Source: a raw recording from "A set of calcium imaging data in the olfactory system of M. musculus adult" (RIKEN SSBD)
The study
The authors use in vivo two-photon GCaMP imaging in adult mice at several stages of the olfactory system (sensory neuron cell bodies, their axon terminals in glomeruli, mitral/tufted cells) to compare activity during nasal airflow and during odors at several dilutions.

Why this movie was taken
It is one recording of that collection, not chosen for its content. A tracheotomized mouse receives artificial sniffing (inferred, one cycle per 0.6 s) and butyric acid 1:100 (inferred from the file label) for 12 s. Onset is not recorded; about 55 s is inferred from other trials, so the odor would end near 67 s. GCaMP3 reports calcium in mitral/tufted cells, inferred to be dendrites in glomeruli. Both panels show the same 473 x 24 µm strip. Top: fluorescence (gray). Bottom: dF/F against the 48-53 s mean; black no change, red +30%, yellow +80%, white +150% or more, blue -25%, cyan -50%. 257 frames, 0.109 s apart, each the mean of 3 scans, cover 48.0-75.8 s of an 81 s recording. Blurring limits fine detail; motion and bleaching are uncorrected, so shifts or drift can mimic signal changes.

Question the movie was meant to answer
Does fluorescence in this strip change around the odor exposure or with the sniff cycle, and if so where, when and in which direction?

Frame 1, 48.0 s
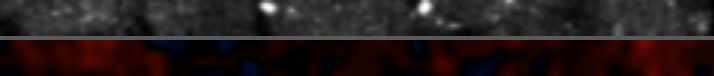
In this strip of olfactory bulb, mitral and tufted cells spread their apical dendritic tufts inside glomeruli, where they receive glutamate from sensory axons that, in mouse, converge by receptor type. When that input depolarizes a tuft, calcium enters through receptors and voltage-gated channels, and GCaMP3 brightens. Periglomerular and short-axon cells can inhibit the same circuit, so an odor may raise calcium in some glomeruli and lower it in others. Airflow itself can also drive sensory neurons, partly through their mechanosensitivity. The tracheotomy separates nasal airflow from breathing, so the imposed sniff sets the input rhythm, and butyric acid will test what odor adds to it.

The bulb is now at its pre-odor baseline, probably with clean air being drawn through the nose. Dim, grainy neuropil patches tens of micrometres wide, separated by darker gaps, fit neighbouring glomeruli. Two compact bright spots about 10 µm across may be cell bodies or thick dendrites with much indicator; their brightness alone does not mean they are active. Calcium signal sits slightly above the reference mean in the neuropil near both ends of the strip and close to it between them. This could be one phase of sniff-driven activity, spontaneous activity, or slow drift, and a single frame cannot separate these.

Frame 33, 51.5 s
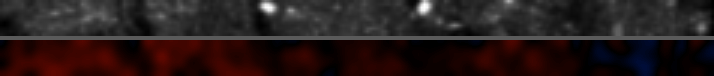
Before any odor, the mitral and tufted tufts are already following the imposed sniff. In the neuropil at the end nearer the first bright spot, and just beyond the second one, calcium signal rises and falls about once every 0.6 s, the expected pump cycle. Pulses crest near 48.5, 49.1, 49.7, 50.4, 50.9 and 51.5 s, each swinging roughly 5% either side of the reference. Drift or bleaching would not do this.

In other work, sensory neurons and bulb output neurons lock to the sniff without odor, partly because airflow excites the sensory neurons mechanically [PMC7378796]. That is the likeliest drive here. Glomeruli differ in how strongly they follow: the far end swings about half as much, and tufts between the two spots by only about 1-2%, apparently about 0.1 s earlier. The bright structures move sideways by only about 0.1 µm with the cycle, so lateral motion is not the cause. Slight axial motion could add to the swings, but would not readily give neighbouring glomeruli different timing. There is no sustained response and no sign of strong firing.

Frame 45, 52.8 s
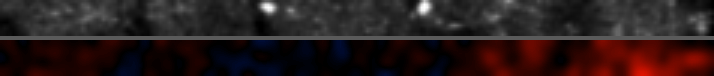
Mitral and tufted tufts toward the far end have begun a calcium burst of their own, on top of the sniff-locked pulses. Their neuropil stays at or below reference from 51.7 to 52.6 s, then climbs to about +12% on average by 52.8 s, with patches above +25%, and the raw fluorescence brightens too. The tufts just beyond the second bright spot also rise, to about +7%, but that is no larger than the pulses they give every 0.6 s and its timing fits the next one. The rest of the strip stays near reference apart from its own small swings.

Such a quick, local onset fits a synchronous burst in one glomerulus or two neighbours: in other work, tufts sharing a glomerulus are synchronised by common sensory input, external tufted cells, gap junctions and glutamate spillover. It starts with an airflow pulse, so airflow may have triggered an already excitable glomerulus. Odor is less likely unless it began before the inferred 55 s. The compact bright structures hold position, arguing against a large sideways shift. Whether the burst outlasts this sniff is still open.

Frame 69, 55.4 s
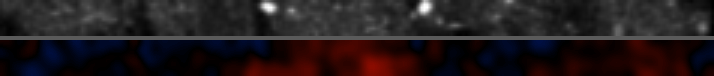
The far-end calcium burst has died away, so it was a transient and not the start of a sustained response. It fades over more than a second in pulses at about 52.9, 53.3 and 54.0 s, each smaller than the last, and is gone by 54.2 s. The burst therefore rides on the imposed sniff: airflow input probably re-excites those tufts each cycle while their raised excitability runs down. The tufts just beyond the second spot are back at reference by 53.0 s and only keep their usual sniff-locked swings, which supports a separate glomerulus.

The neuropil at the opposite end follows the same roughly 0.6 s cycle, so its dips near 53.6, 54.2 and 54.8 s are airflow phase and not inhibition by the burst.

At 55.4 s, tufts between the two bright spots show a new modest rise, about +5-10% and strongest near the second spot, at least as large as their largest earlier swings. Most of the strip is still near the low point of its sniff cycle. This falls close to the inferred odor onset, but a single spontaneous or airflow-driven burst would look the same; persistence would favour odor.

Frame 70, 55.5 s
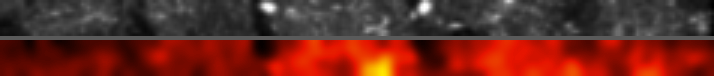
Mitral and tufted tufts across almost the whole strip have now been driven together, most likely by the first strong volley of odor-evoked sensory input. Within one frame interval of about 0.1 s, calcium signal rises to roughly +80% in the neuropil between the bright spots, near the second one, where the raw fluorescence also brightens. It reaches about +30 to +45% beyond the second spot, where tufts had been at or below reference, but stays weaker toward the opposite end. The modest rise at 55.4 s now looks like the leading edge of this response rather than a separate local burst.

The two compact structures and the dark gap beside the first stay near reference and in place, which argues against a gain change or large movement. A concentrated odor probably recruits many glomeruli, with the graded amplitudes reflecting receptor affinity and local inhibition. The rise far exceeds earlier fluctuations and falls near the inferred onset, but persistence must still separate odor from an unusually strong airflow or spontaneous burst.

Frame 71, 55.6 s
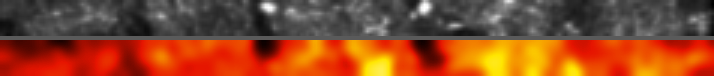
The odor-like volley is still building across the whole strip, and the mitral and tufted tufts that lagged are now well into their rise. In one more frame interval, the neuropil before the first bright spot goes from roughly +15-20% to +35-45%, with its raw fluorescence brightening too. Tufts just beyond the second spot gain most, more than doubling to about +60% and reaching +80% in places. The early leader near the second spot is still climbing as well, by about 20 points to +65% on average and +100% at its brightest, so it has not levelled off. Part of the gradient I attributed to receptor affinity and inhibition at 55.5 s was therefore a difference in timing, with the territory before the first spot about 0.1 s behind.

Stronger or earlier sensory input could bring some glomeruli to threshold sooner, while GCaMP3's slow binding and the three-scan averaging smear the order. Both compact structures hold position and stay near reference, while the lower part of the dark gap beside the first gains some signal, possibly scattered from its neighbours. A patch at the opposite end stays low, so recruitment is broad but uneven. Only persistence over further sniffs can distinguish odor from one strong airflow-driven burst.

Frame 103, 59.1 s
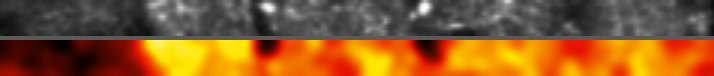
The mitral and tufted tufts have held their calcium rise for more than three seconds, and every imposed sniff now drives a clear pulse on top of it. This strongly favours butyric acid over a single airflow-driven burst. The first volley levels off near 55.8 s; the next two lift the signal in steps to its peak, about +105-118% in several regions at 56.3-57.0 s. Further crests follow at about 57.6, 58.1 and 58.8 s. Just beyond the second spot and near it, calcium falls by about 30 points between crests, far more than before odor, so tufts partly recover between sniffs. Tufts between the spots lead each cycle and those before the first spot trail by about 0.1 s, repeating the order of the onset. Such regional timing is hard to explain by tissue motion.

The sniff-averaged response is now falling, and territories diverge. Tufts before the first bright spot stay highest, near +80-90% on average, those just beyond the second spot are near +75-80%, and the far end is near +60%. Across a sharp border, probably a glomerular edge, the opposite end peaks early near +37% and falls to about +15%. The frame at 59.1 s is a trough and exaggerates these losses.

With odor presumably still present, this suggests receptor adaptation or GABAergic inhibition of terminals and tufts; uniform bleaching would not differ by territory.

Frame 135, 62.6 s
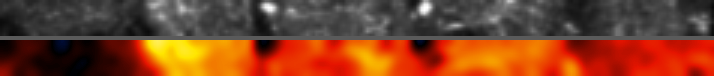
The odor response keeps adapting at different rates across glomeruli, while each sniff still drives a separate calcium pulse in the mitral and tufted tufts. Averaged over the sniff, the territory before the first bright spot eases from about +90% to +75% on its outer side and from +80% to +60% nearer the spot. Tufts between the spots fall to about +45%, with a stronger patch near +65% beside the second, and those just beyond it to about +55%. The far end adapts fastest, losing nearly half its signal, from about +55-65% to +25-35%, throughout this stretch.

The pulses stay about 0.6 s apart. They remain deepest near and just beyond the second spot, where calcium swings by about 25-30 points, so sensory drive returns with every sniff even as its average effect weakens. With butyric acid presumably still flowing, receptor adaptation and local inhibition could both contribute, though this movie cannot separate them. The opposite end approaches baseline, with patches just below it.

At 60.0-60.3 s the tissue shifts by about 4 µm and is nearly back by 60.4 s, so the apparent drops beside both compact structures then, and the patchy rises elsewhere, should not be read as neural events.

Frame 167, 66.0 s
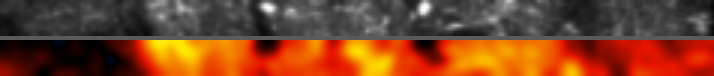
The mitral and tufted tufts are still adapting, but slowly, while butyric acid is presumably still flowing. Averaged over each sniff, the territory before the first bright spot declines from about +70% to +55% on its outer side and from +60% to +45% nearer the spot. Tufts just beyond the second spot ease from +60% to about +50%, and those between the spots from about +43% to +36%. The far end sags proportionately more, to about +20-25%. This is a slow approach to a plateau rather than a finished one.

Each sniff continues to renew the drive. Crests follow one another at about 63.0, 63.5, 64.1, 64.7, 65.4 and 65.9 s, and the rise at 63.0 s is no larger than the one before it. Just beyond the second spot, calcium still swings by about 25-30 points per cycle, against 10-15 between the spots; the far end swings by about 10. Renewed sensory input at each sniff, set against receptor adaptation and local inhibition, would give this pattern.

The opposite end hovers a few percent above baseline with its own small sniff-locked swings; its below-reference patches come and go with that cycle, which argues against sustained suppression.

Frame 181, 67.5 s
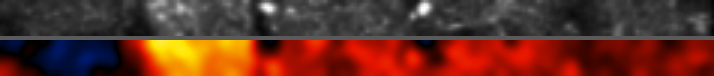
The sniff-driven odor response is probably ending, with mitral and tufted tufts in different glomeruli losing drive at different times. Two more full volleys arrive near 66.6 and 67.1 s, each reaching about +65% just beyond the second spot, with troughs near +35% between them. Then calcium there and between the spots drops straight through the usual trough, to about +20-30% at 67.5 s. The territory before the first spot instead crests at about +73% near 67.2 s, higher than on the previous sniffs, and is still near +67%. That divergence argues against simple dimming or a uniform shift; continued input or slower receptor deactivation could sustain it. The timing fits the inferred offset near 67 s.

The roughly 0.6 s alternation is the same rhythm that has run since before the odor, and it is best explained by sensory input arriving with each sniff. The weakly responding opposite end, which usually swings with the cycle around a few percent above reference, also slips just below it. Its loss at the same time suggests that odor had been holding it up too.

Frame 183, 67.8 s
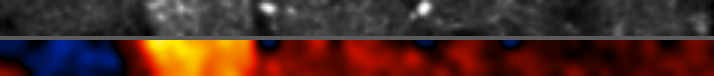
The mitral and tufted tufts beyond the first bright spot keep losing calcium, strengthening the case that their odor drive is being withdrawn. Between the spots and just beyond the second, signal falls step by step from about +20-30% to +10-20%, and much of the far end approaches +5-10%. The next sniff-driven pulse is due at about this time, but those tufts show none. The smooth decline fits the loss of odor-driven input, with calcium clearance and GCaMP3's slow unbinding setting the visible pace.

The territory before the first spot does give one more small rise, from about +67% to +72% at 67.7 s, before slipping to about +65%. It ends sharply beside its declining neighbours. Lingering odor acting on more sensitive receptors, or activity sustained within that glomerulus, could maintain it.

The opposite end also sinks to about 5% below reference. The bright structures do not move, and the loss accompanies the wider fall, so it is more likely lost drive than a shift of the tissue, though a slight axial movement cannot be excluded. The fall by itself does not show active inhibition.

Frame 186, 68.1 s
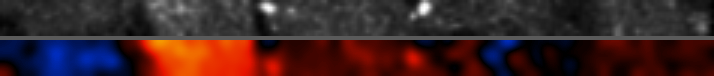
The last strongly active glomerular territory is now losing drive too, as odor withdrawal reaches its mitral and tufted tufts. Before the first bright spot, mean calcium signal falls from about +65% to +40% on the outer side and from +54% to +35% nearer the spot by 68.0 s, and the raw fluorescence dims with it. The fall then halts: at 68.1 s both halves are level or slightly higher, with the brightest outer part still near +50%. Losing over a third of the signal in about 0.2-0.3 s is plausible for GCaMP3 after a sharp cut in input, as calcium is cleared and leaves the indicator. The halt suggests that some input remains.

Elsewhere the tufts drift down to about +2-12%, and the sniff-locked pulse due near 67.7 s has not appeared there, which also favours odor offset. A patch beyond the second spot slips below reference, possibly from local inhibition or lost airflow drive. The opposite end reaches about 8% below reference, as low as its deepest pre-odor troughs. A small axial shift remains possible, though it could hardly explain the larger fall.

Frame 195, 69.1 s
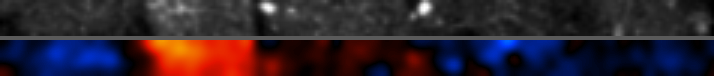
The glomeruli are separating again as the odor response winds down: mitral and tufted tufts beyond the second bright spot have lost their remaining drive, while those before the first spot keep a substantial, sniff-timed calcium signal. From 68.4 s the neuropil just beyond the second spot stays mostly below reference, and the far end slips to slightly negative by 69.1 s. Tufts between the spots fade to about +5%.

The territory before the first spot recovers to about +50% on average near 68.4 s and crests again, lower, near 69.0 s. Crests about 0.6 s apart suggest that each sniff still brings it weak input. Odor retained in the nose or delivery line is a likely source; in other work with artificial inhalation, small responses just after odor offset were attributed to incomplete odor clearance [PMC6597857]. Slow receptor deactivation could add to it.

The opposite end sits steadily about 9% low with little of its former sniff swing. It dropped there within a second of the odor ending, too fast for bleaching, and the strip has not shifted sideways. Reduced airflow-driven input or post-odor inhibition would fit; an axial focus change is harder to exclude.

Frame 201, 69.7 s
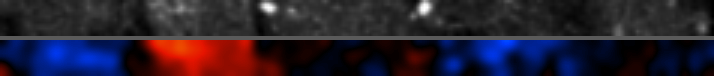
The mitral and tufted tufts before the first bright spot are now the only ones with a substantial odor aftereffect, and it drains in sniff-timed steps. Their mean calcium signal falls from about +40% to +32% by 69.3 s, rises again to about +39% at 69.5 s, then drops to about +26%; the half nearer the spot follows at a lower level. The rebound continues the roughly 0.6 s series of crests, so weak input probably still arrives with each sniff, from lingering butyric acid. The net decline is much slower than the fall around 68 s, so calcium clearance and GCaMP3 unbinding alone probably do not set the pace.

Between the spots, most tufts reach baseline by about 69.6 s, leaving a small remnant beside the second spot. Just beyond it, neuropil lies about 7-10% below reference, with deeper patches, while the far end drifts back toward zero. That local difference is hard to attribute to uniform bleaching. Inhibition or lost airflow drive fits better, and the opposite end is similarly low with little sniff swing; uneven focus remains possible.

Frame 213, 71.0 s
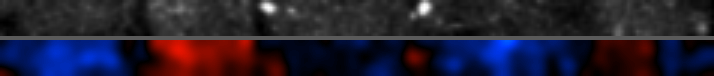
Mitral and tufted tufts near the far end have fired a brief local burst after the odor response there had ended. Their neuropil is slightly below reference at 70.4 s, rises to about +5-10% at 70.7 s, peaks at about +10% on average and +20-25% in places at 70.8 s, and has mostly fallen back by 71.0 s, with the raw fluorescence brightening slightly at the peak. The neuropil just beyond the second spot stays about 10% low, so a strip-wide shift is unlikely. The burst resembles the pre-odor event near 52.8 s. Spontaneous or airflow-driven input shared within that glomerulus probably causes it, and its return suggests these tufts are excitable again.

The territory before the first spot continues its sniff-timed crests, near 70.0 s (+38% on average) and 70.6 s (+33%), with troughs at 69.8, 70.4 and 71.0 s that fall to about +17%. Each sniff thus still brings weak input, probably residual odor, and its effect is shrinking. The small dips elsewhere at 70.4 s have the same timing, as expected if airflow still drives those glomeruli slightly. Tufts between the spots settle just below reference, except for the small remnant beside the second.

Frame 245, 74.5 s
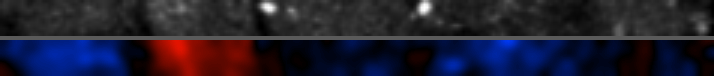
The mitral and tufted tufts before the first bright spot hold a low, pulsing calcium signal some seven seconds after the inferred odor offset. It crests with the sniff at about 71.2, 71.9, 72.4, 73.1, 73.7 and 74.4 s, varying in size. Averaged over the cycle, its outer half stays near +18-20%, apart from a weaker spell near 73.5 s (+13%); the half nearer the spot runs at about +9-14%. A cluster about 15 µm across on the outer side is brightest, at about +20-35%. Calcium from the odor response should have cleared by now. The repeated crests make renewed weak input the likelier explanation, from retained odor or from airflow acting on receptors that are still sensitised. A small focus change could add a lasting offset but would not by itself give pulses.

The far-end tufts pulse to about +7% again near 71.3 and 72.0 s and are slightly below reference by 72.8 s; the earlier burst was therefore a run of sniff-timed pulses. They rise faintly once more near 74.3 s. Beside the second spot, the remnant fades to a few percent. The lowered neuropil beyond it and at the opposite end stays about 10% low with only faint sniff swings, which leaves reduced drive, prolonged inhibition and focus offset unresolved.

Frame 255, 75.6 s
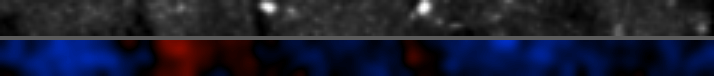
The mitral and tufted tufts before the first bright spot are probably losing their last residual input. After a trough at 74.7 s, one more sniff-timed pulse lifts their mean calcium signal to about +18% on the outer side and +14% nearer the spot at 74.9 s, about 0.6 s after the crest near 74.4 s. It then falls steadily to about +9% and +3% by 75.6 s. The next pulse is due near 75.5 s and does not appear. Fading retained odor would fit, though pulses have varied in size before and one missing crest is weak evidence that the input has ended. A small focus offset could still contribute to the persistent outer cluster.

The dip and recovery are too fast to be odor clearing from the nose; they are the sniff rhythm on a falling baseline. The remnant beside the second spot wavers by a few percent with no consistent relation to this territory, so slight motion at that bright edge is likelier than renewed firing. The far end settles slightly below reference, while the opposite end and the neuropil beyond the second spot stay about 10% low, leaving inhibition and focus drift unresolved.

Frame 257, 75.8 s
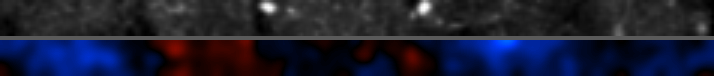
The mitral and tufted tufts before the first bright spot end the recording close to baseline, with their residual input nearly spent. The outer side slips from about +9% to +5% on average, with its brightest part near +10%, while the half nearer the spot gains only about three points, from +3% to +6%. Both are at or near their lowest since the odor ended. Whether another sniff-timed pulse would follow cannot be told from the last fraction of a cycle, but no strong residual drive remains.

Beyond the second spot, one small patch at the strip's edge reaches about -30% at its lowest point, while the surrounding neuropil stays about 10% low. Inhibition confined to a few tufts is possible, but the patch has wandered over a similar range since the odor ended and a faint bright process lies at that edge, so slight motion is likelier. The remnant beside the second spot changes by only a few percent. Elsewhere the glomeruli show no new response.

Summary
Mitral and tufted cell tufts receive sensory-axon input in glomeruli, where local inhibition shapes their response, and GCaMP3 reports their calcium. From 48 to 55 s the tufts already pulsed weakly with the 0.6 s sniff, by about ±5% at the near end and just beyond the second bright spot and less elsewhere. The far end added a burst at 52.8-54 s. At 55.4-55.6 s calcium rose across nearly the whole strip, first between the spots and about 0.1 s later before the first spot. It peaked at 56.3-57.0 s at roughly +105-118% in several regions. The near end responded only modestly (+37%) and adapted within a few seconds. Every sniff then drove a pulse on top of a slowly declining response, probably through receptor adaptation and local inhibition. After a last full volley near 67.1 s, the tufts beyond the first spot lost their response within about a second. The territory before that spot fell by over a third near 68 s, then gave shrinking sniff-timed pulses almost to the end. A small far-end burst occurred near 70.8 s. The near end and the neuropil beyond the second spot finished about 10% below reference.

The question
Yes on each part, though the cause is partly inferred. Calcium rises around the inferred odor exposure: it begins at 55.4 s, is widespread at 55.5 s, persists for about 12 s and falls mainly from 67.3 to 69.7 s. The strongest late response lies before the first bright spot (67.7 s). Calcium also follows the sniff cycle: pulses average 0.60 s apart before and during the odor. The peak-to-trough swing just beyond the second spot grows from about 10 to 25-30 points with odor. Three repeats show the same rhythm, with pulse times that differ relative to the recording start. Glomeruli peak up to about 0.1 s apart and sideways motion is only about 0.1-0.2 µm, so neural drive is likelier than motion, although axial motion could add a little. Decreases occur at offset: the near end steps from about +3% to -9% within a second and the region beyond the second spot ends similarly low. The repeats share these decreases, so uniform bleaching and a chance focus shift are unlikely causes. Onset and sniff were not recorded and there is no clean-air trial, so attribution to butyric acid is strong but indirect.

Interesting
1. The order of the odor onset recurs at every sniff: tufts between the spots lead and those before the first spot trail by 0.05-0.11 s in all four trials. Arrival time within a sniff may help identify the glomerulus. I am confident of the order, less of its cause. Imaging the sensory terminals at a higher frame rate, with a recorded sniff trace, would show whether the order is already present in the input.

2. The territory before the first spot adapts relatively little and keeps pulsing for seven seconds after odor, ending sharply beside its neighbours. A sensitive receptor type responding to retained odor would explain this; in other work small post-odor transients were attributed to incomplete clearance [PMC6597857]. I am confident of the time course, moderately of the cause. Measuring odor concentration in the nose, with a dilution series, would test it.

3. Near-end tufts lose most of their airflow pulses after odor (amplitude from about 4% to 1%), while the neuropil level drops to just below its earlier troughs; the same happens more weakly beyond the second spot. This suggests that odor leaves these circuits less responsive to airflow, through receptor adaptation or inhibition. Confidence is moderate, because a simultaneous change in airflow is not excluded. Blank trials with recorded flow, a calcium-insensitive reference and GABA receptor block would separate these.

